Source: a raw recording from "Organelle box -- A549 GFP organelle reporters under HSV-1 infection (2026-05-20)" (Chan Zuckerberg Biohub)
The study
Live A549 human lung adenocarcinoma cells, each well carrying one GFP-tagged organelle marker, are left uninfected or infected with mCherry-tagged herpes simplex virus 1 (HSV-1) at MOI 3 and imaged every 3 h on a spinning-disk confocal.

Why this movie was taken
It is one of 16 infected fields (well B2) with this marker; 9 uninfected fields (well A2) are the control. The collection records organelles with and without infection; nobody chose this field for what it shows. Four panels of one field: top left, GFP-GOLGA2 (Golgi marker), a maximum projection that may not span the cells' whole depth; top right, label-free phase reconstructed from brightfield, one plane; bottom left, viral mCherry, which fills infected cells, one plane; bottom right, Hoechst (DNA), one plane. Only 8 frames: 0, 3, 6, 9, 12, 15, 18 and 21 h after virus was added. 0.349 µm per pixel. Fluorescence is reduced in size, with gamma 0.7 and fixed contrast; the brightest parts can saturate. Bleaching, drift and focus are not corrected. Cells can move, divide or detach unseen between frames, and fields of one well may overlap.

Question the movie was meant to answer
Do the Golgi marker, cell shape, nuclei and viral mCherry signal change over 21 h after virus is added, and if so when and in which cells?

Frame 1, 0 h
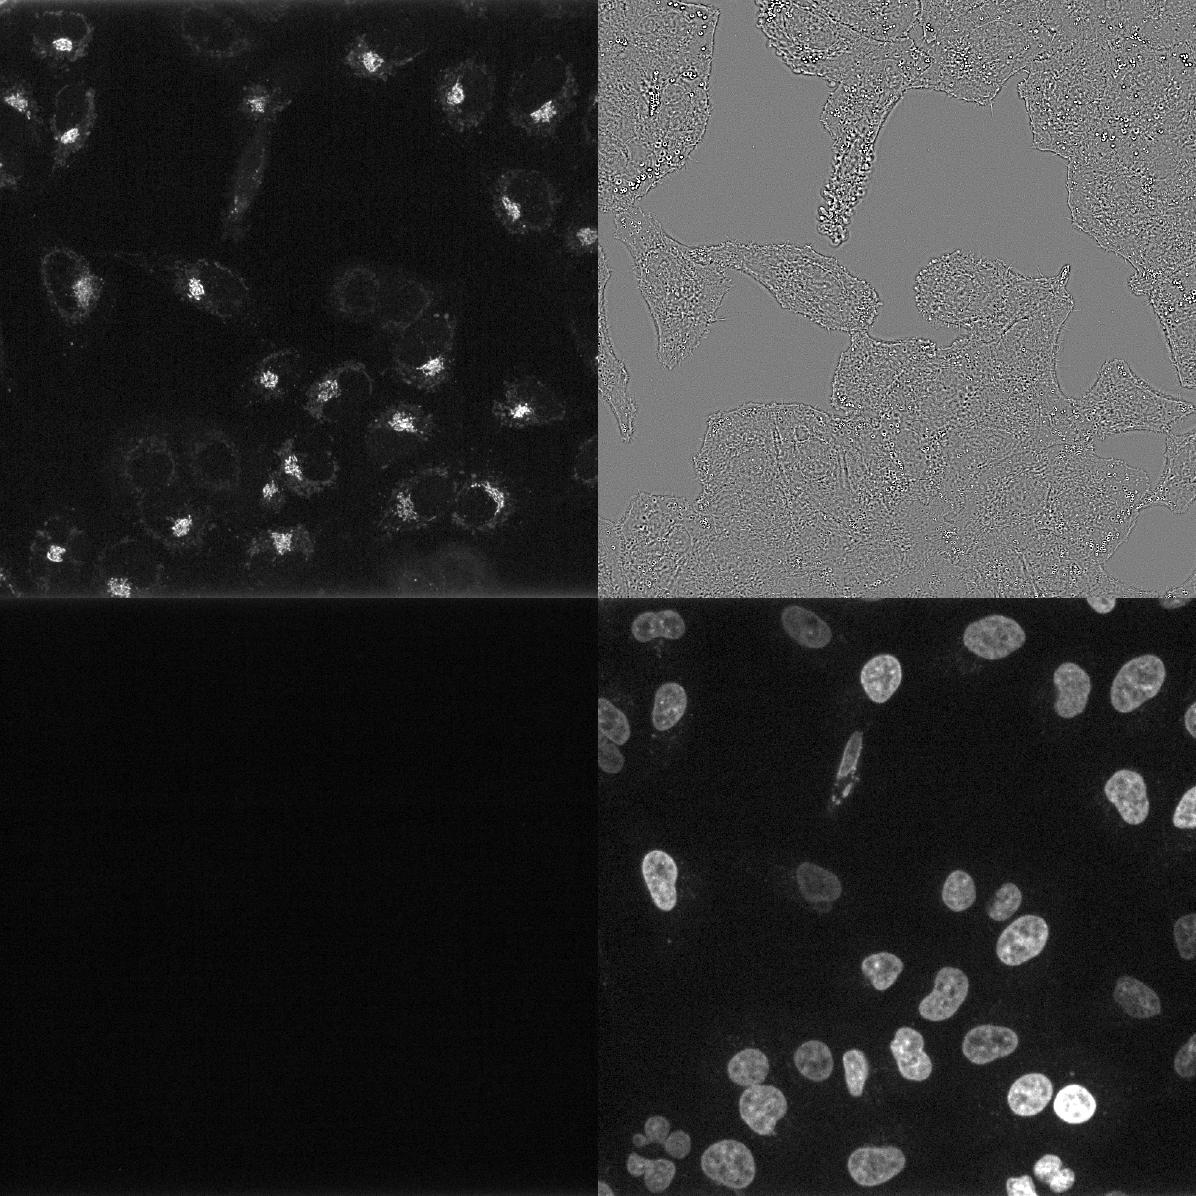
These A549 lung epithelial cells carry GFP on GOLGA2 (GM130), a matrix protein of the cis-Golgi that helps tether incoming ER-derived vesicles and link cisternae into a ribbon. In interphase cells, dynein normally gathers that ribbon beside the nucleus along microtubules. HSV-1 delivers its genome to the nucleus, replicates and assembles capsids there, then takes its envelope from Golgi/endosomal membranes. In other work, late HSV-1 infection disperses the Golgi, so the experiment asks whether and when this organelle breaks up relative to viral mCherry expression.

At 0 h the cells look uninfected: the mCherry panel is dark, as expected before viral genes have been expressed, so it cannot tell which cells have taken up virus. Most cells hold GOLGA2 in one compact, granular juxtanuclear cluster. A few show only a faint perinuclear rim, probably from low expression or a Golgi outside the projected depth. The cells are flat and spread, in islands separated by bare substrate, and most nuclei are smooth ovals with textured chromatin.

Some abnormality predates any viral effect. A narrow cell in the upper gap has a shrunken, broken nucleus and is probably dying, and a cluster of small nuclear lobes at the lower left suggests an earlier faulty division. Neither should later be credited to HSV-1.

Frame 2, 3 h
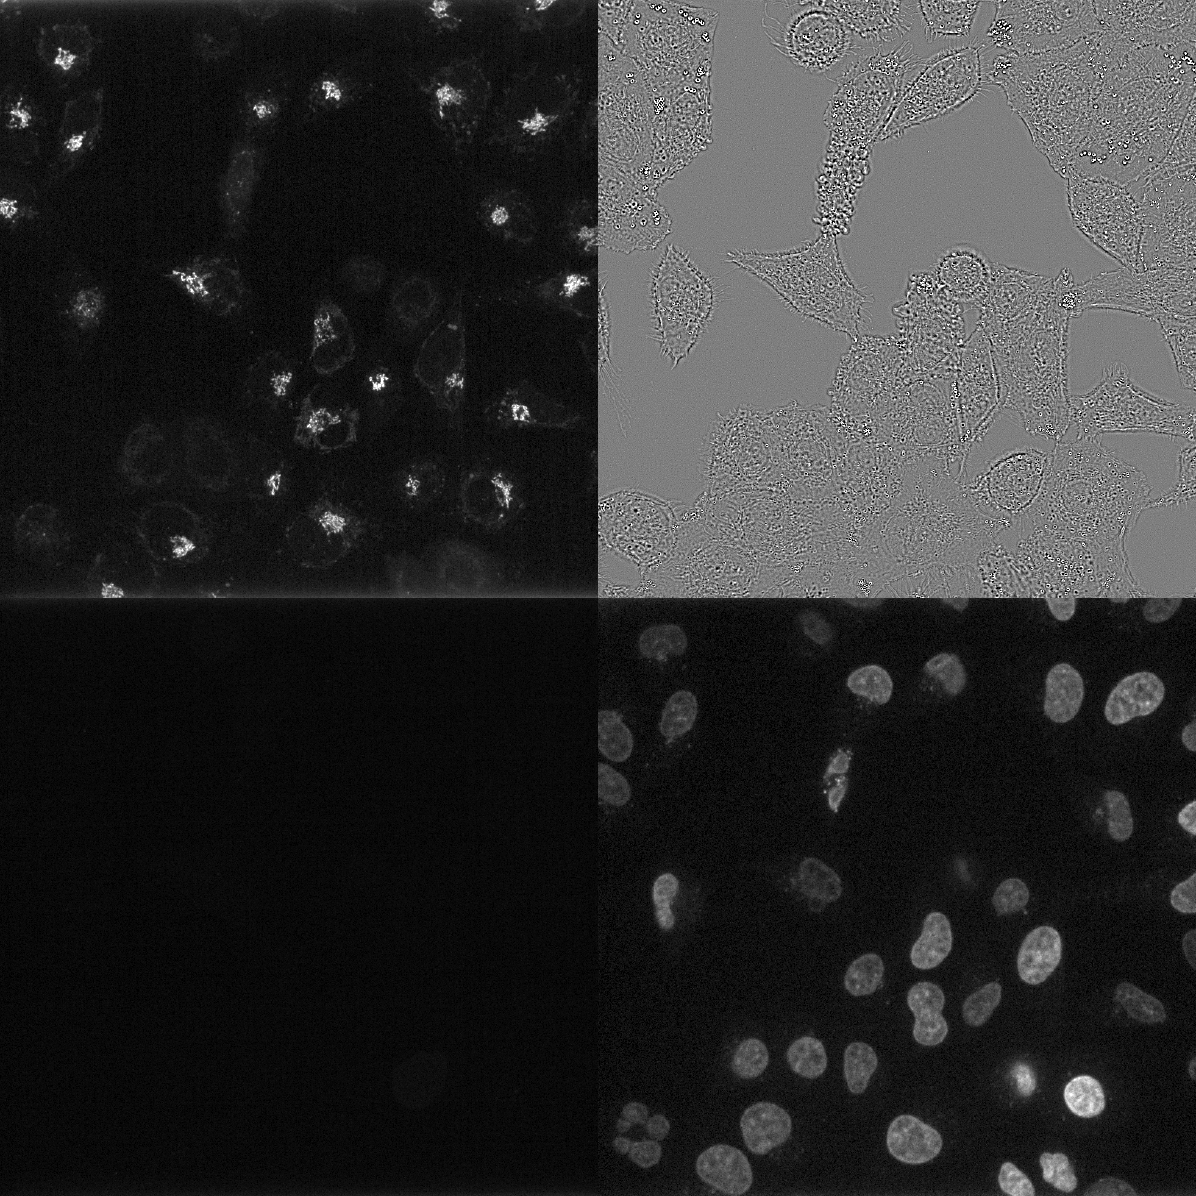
The first viral gene expression is starting in a very few cells. Between the lower nuclei a very faint mCherry glow fills a cell that has rounded up, with its nucleus blurred as it rises out of the focal plane. A second rounded cell near the top edge glows more weakly, and the pointed cell shows barely a trace. The lower cell's GOLGA2 remains a small juxtanuclear cluster, so any Golgi dispersal has not begun there. Three hours fits immediate-early or early HSV-1 expression; dark neighbours may still carry virus below detection.

Several other cells have also rounded or retracted, including the multilobed one and one in the central island, without clear mCherry. Early infection weakening adhesion is the likeliest cause, because the islands in uninfected fields stay flat and spread at this time. Stress from adding virus remains possible if only the infected well was handled that way.

Across the field the Golgi still sits in juxtanuclear clusters while cells migrate and reshape. Hoechst is dimmer overall, probably from focus or bleaching rather than DNA loss. The already dying cell's nucleus is now more fragmented.

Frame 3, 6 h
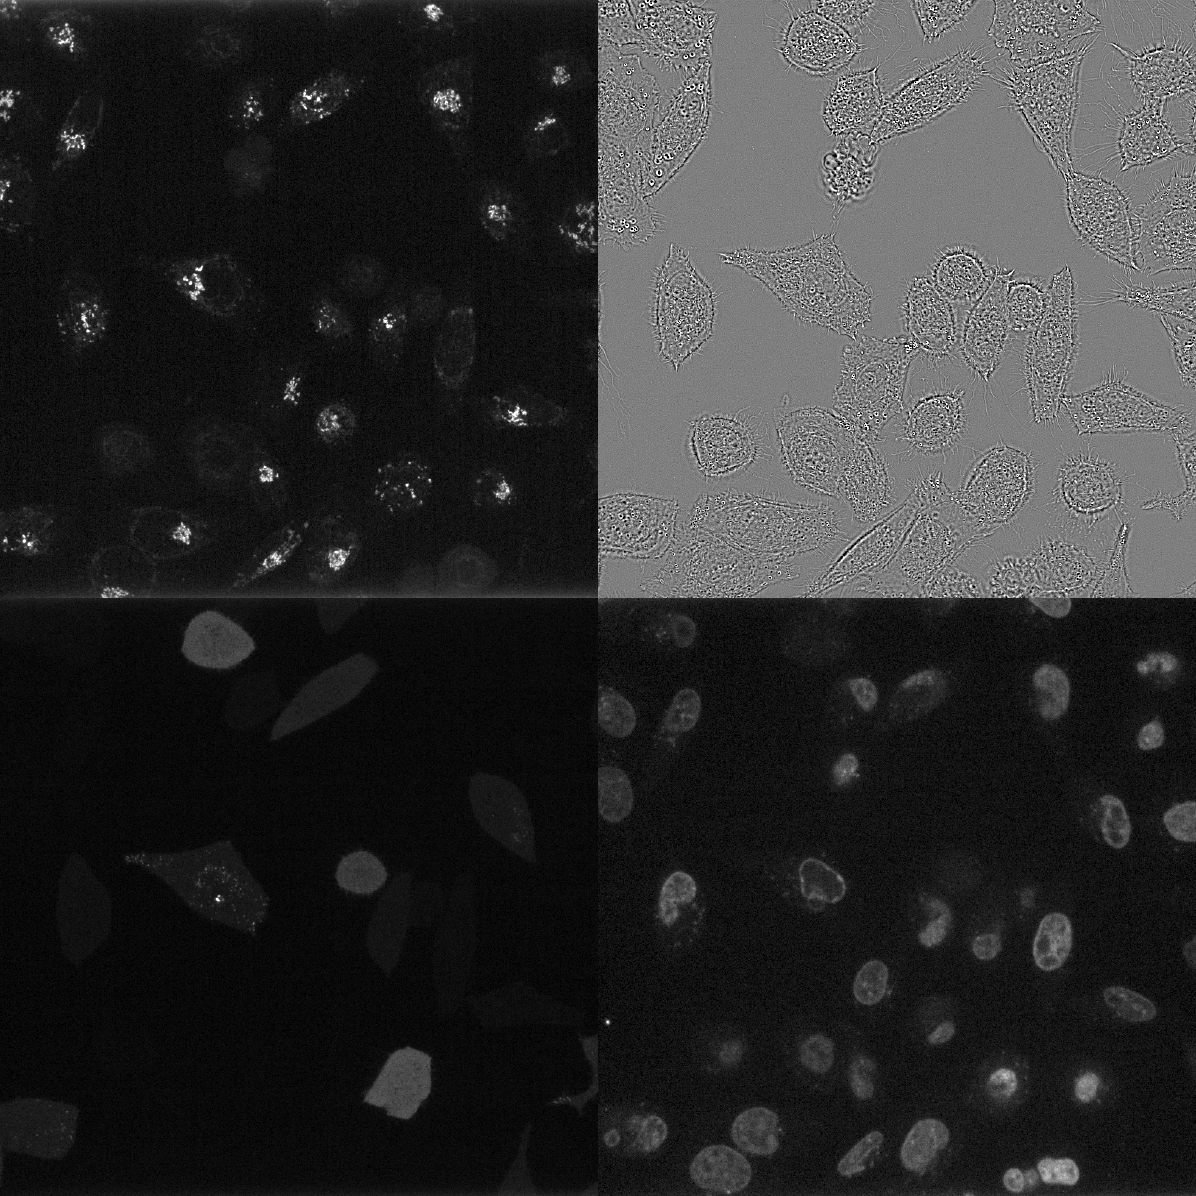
Viral gene expression is now under way in about sixteen cells, at very unequal levels, as expected if cells differ in virus dose and start time. The three brightest had already rounded by 3 h, two of them with faint mCherry then, so rounding and reporter start close together in these cells. This favours early infection over mitosis or motility as the cause. Retraction is now widespread and the islands are splitting into separate cells trailing fibres, including some with no detectable mCherry.

Several nuclei are being reorganised. In the pointed cell, Hoechst has moved to a thin rim around a dark interior, and two others have large dark spaces, probably viral replication compartments displacing host chromatin. The pointed cell, the multilobed cell and a right-hand cell also have mCherry puncta, possibly virus assemblies or endosomes.

Two Golgi clusters have clearly gone. The cell with the strongest mCherry at 3 h now has scattered GOLGA2 puncta, and an elongated cell right of centre, one of those with dark nuclear spaces, has lost its compact cluster and keeps only a faint rim. Others only look looser, and the pointed cell stays clustered despite its altered nucleus. Two of the bright cells never showed a clear Golgi.

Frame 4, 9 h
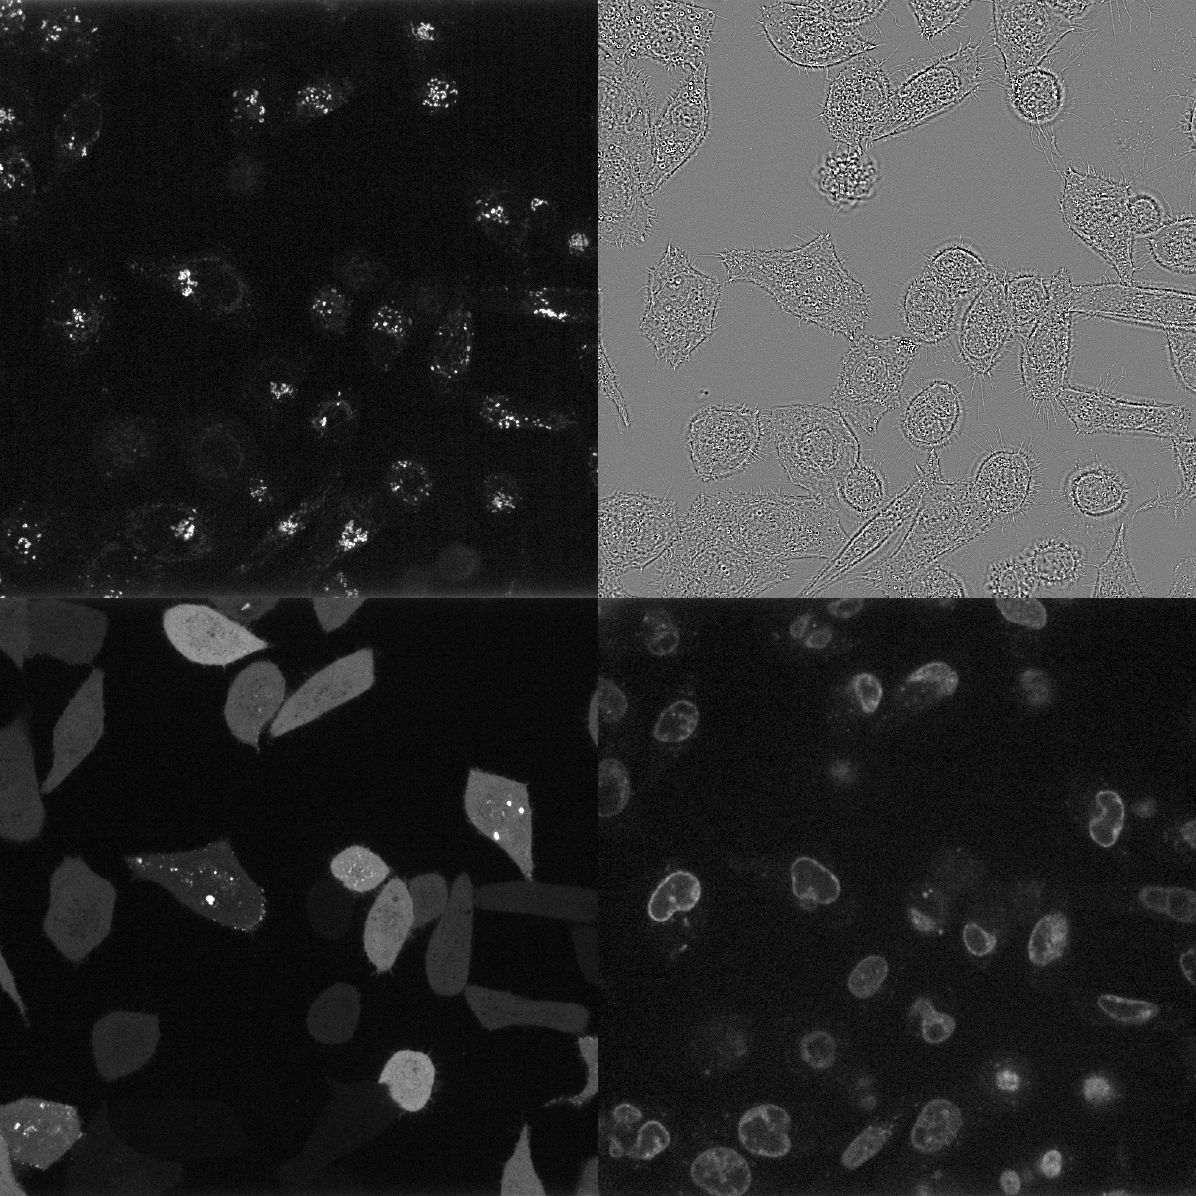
Viral gene expression has spread to most cells: mCherry now fills roughly twice as many as at 6 h, and nearly all earlier positives are brighter. Several cells that were dark at 6 h have lit up, so they were probably infected but later or slower to express. A few rounded cells are still dark, as is the dying one.

Chromatin is being pushed to the edge in more nuclei. The isolated cell left of the pointed one now has a sharp Hoechst rim, consistent with growing replication compartments. mCherry puncta have enlarged in the pointed cell, with others along its margin, and the faint puncta of the multilobed and right-hand cells have become bright. They could be virus assemblies or endosomal accumulations.

Golgi loosening is spreading unevenly. A lower-right cell's cluster has strung out into puncta. The elongated cell right of centre, which had a compact cluster until 3 h and only a rim at 6 h, now shows puncta around its nucleus, so its ribbon was broken up rather than never visible. The pointed cell's Golgi is still clustered, so dispersal does not simply track nuclear change. One newly rounded, mCherry-dark cell also has scattered GOLGA2; mitosis could explain that.

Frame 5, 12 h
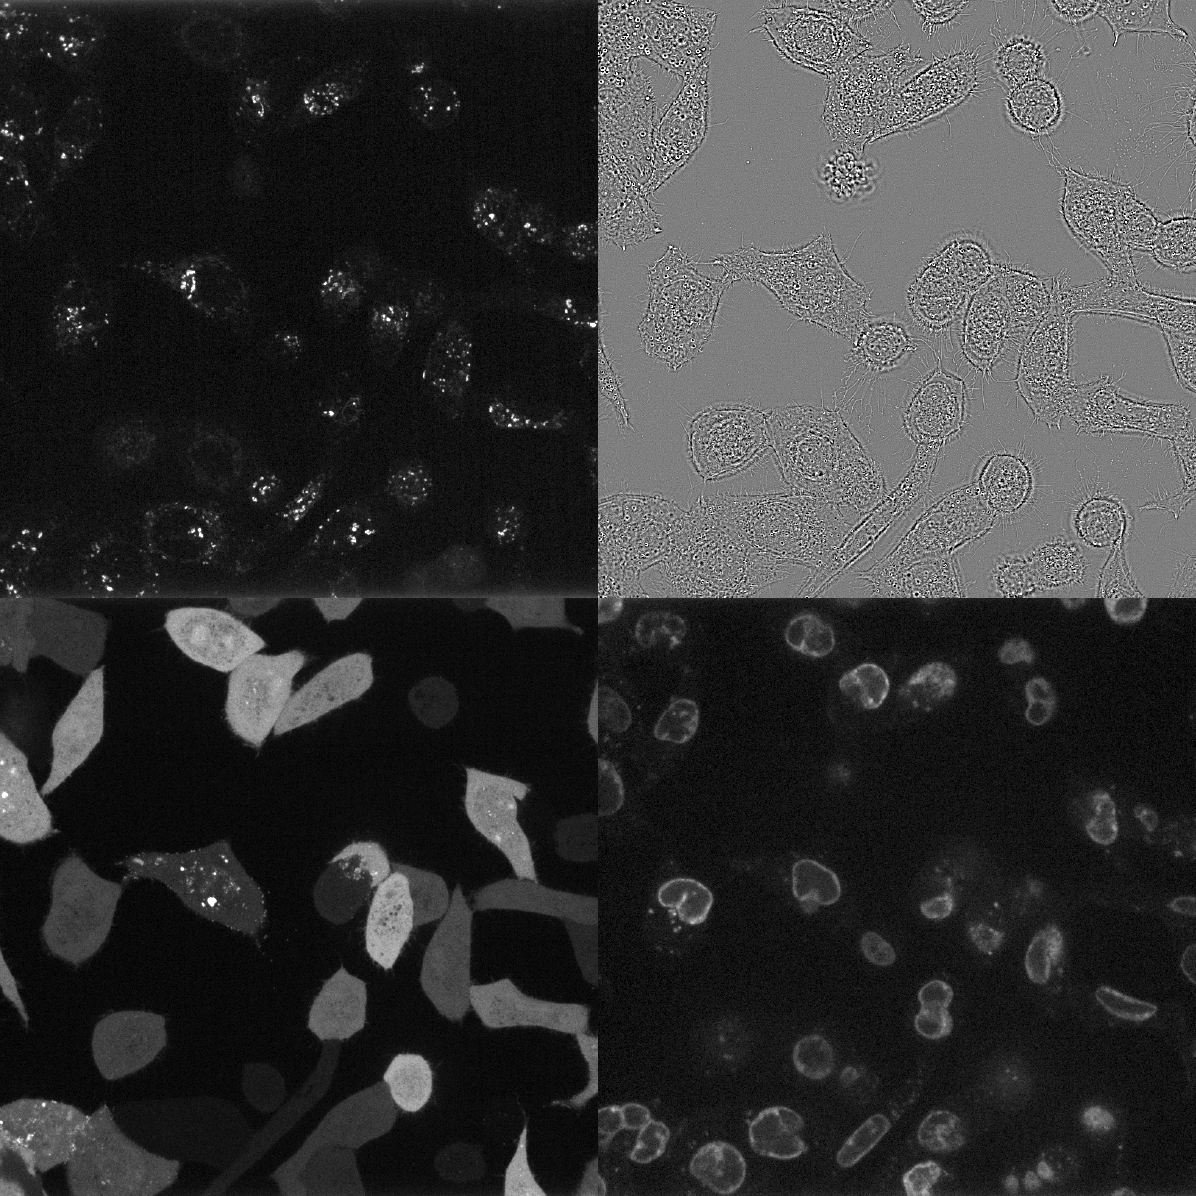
Golgi break-up is becoming common rather than exceptional. GOLGA2 that was clustered at 9 h is now spread as puncta in the right-hand cell with mCherry puncta and in several lower-left cells. Disrupted microtubule anchoring or altered membrane traffic could cause this. The pointed cell remains an exception, with its Golgi still largely clustered.

Viral expression keeps rising: the left-edge cell has brightened strongly and gained puncta, and a rounded cell in the upper right that was dark at 9 h now glows faintly. Its scattered Golgi is now better explained by infection than mitosis, since its nucleus has a rim and is not condensed. In the uppermost bright cell, mCherry is concentrated in patches matching Hoechst-poor nuclear spaces, probably replication compartments.

One bright cell now wraps around a dim neighbour, yet their mCherry stays sharply separated, arguing against fusion. A central cell has rounded up on retraction fibres without detectable mCherry, so rounding still does not require visible reporter.

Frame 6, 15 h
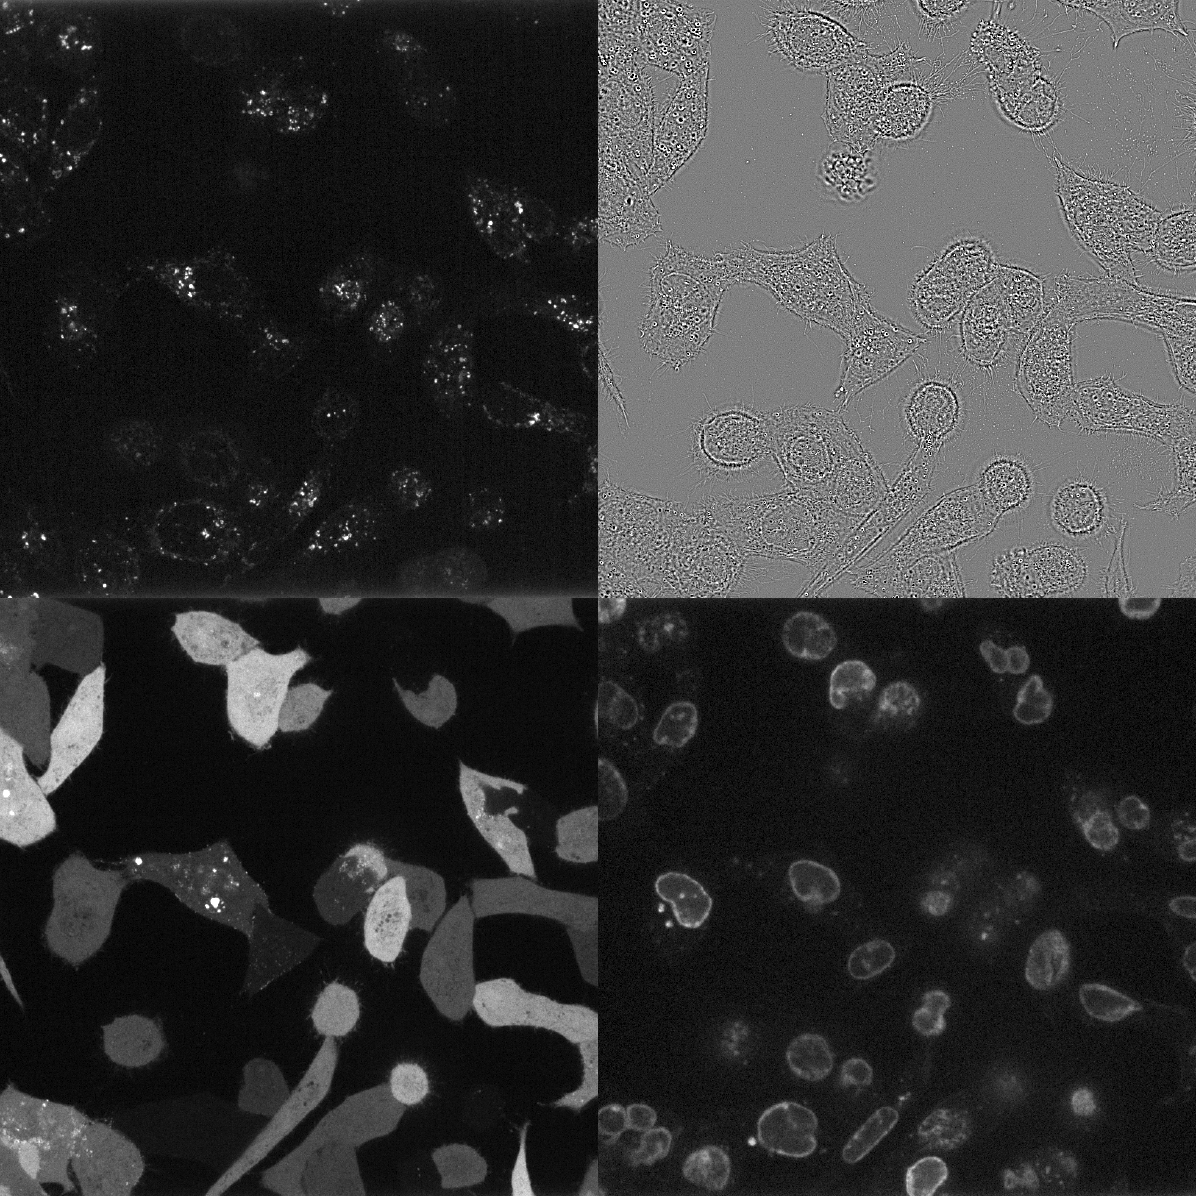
Viral expression is still recruiting late cells. mCherry has risen sharply in the spindle-shaped cell below centre, and also in a rounded lower-right cell, a left-edge cell and the upper-right cell, all dim or dark at 12 h. The upper-right cell's neighbour stays dark, indenting it, so contact has not produced visible expression there.

Rounding proves reversible: the central cell on retraction fibres has respread into a triangle, now with very faint mCherry, an oval nucleus and scattered GOLGA2. Mitosis is unlikely, since its nucleus was an uncondensed oval while it was round and it has respread as one cell. This suggests adhesion and contractility are being remodelled rather than simply lost, although recovery from stress is possible. Others are contracting, notably the elongated cell of the upper trio, which has rounded up. Its mCherry has dropped; moving out of the single plane could explain this, as could leakage or reduced expression.

GOLGA2 puncta are spreading further in the upper and right-hand cells. The pointed cell has more peripheral puncta but keeps its main cluster, while its largest mCherry accumulations persist. More nuclei show smooth Hoechst rims, consistent with continued chromatin displacement.

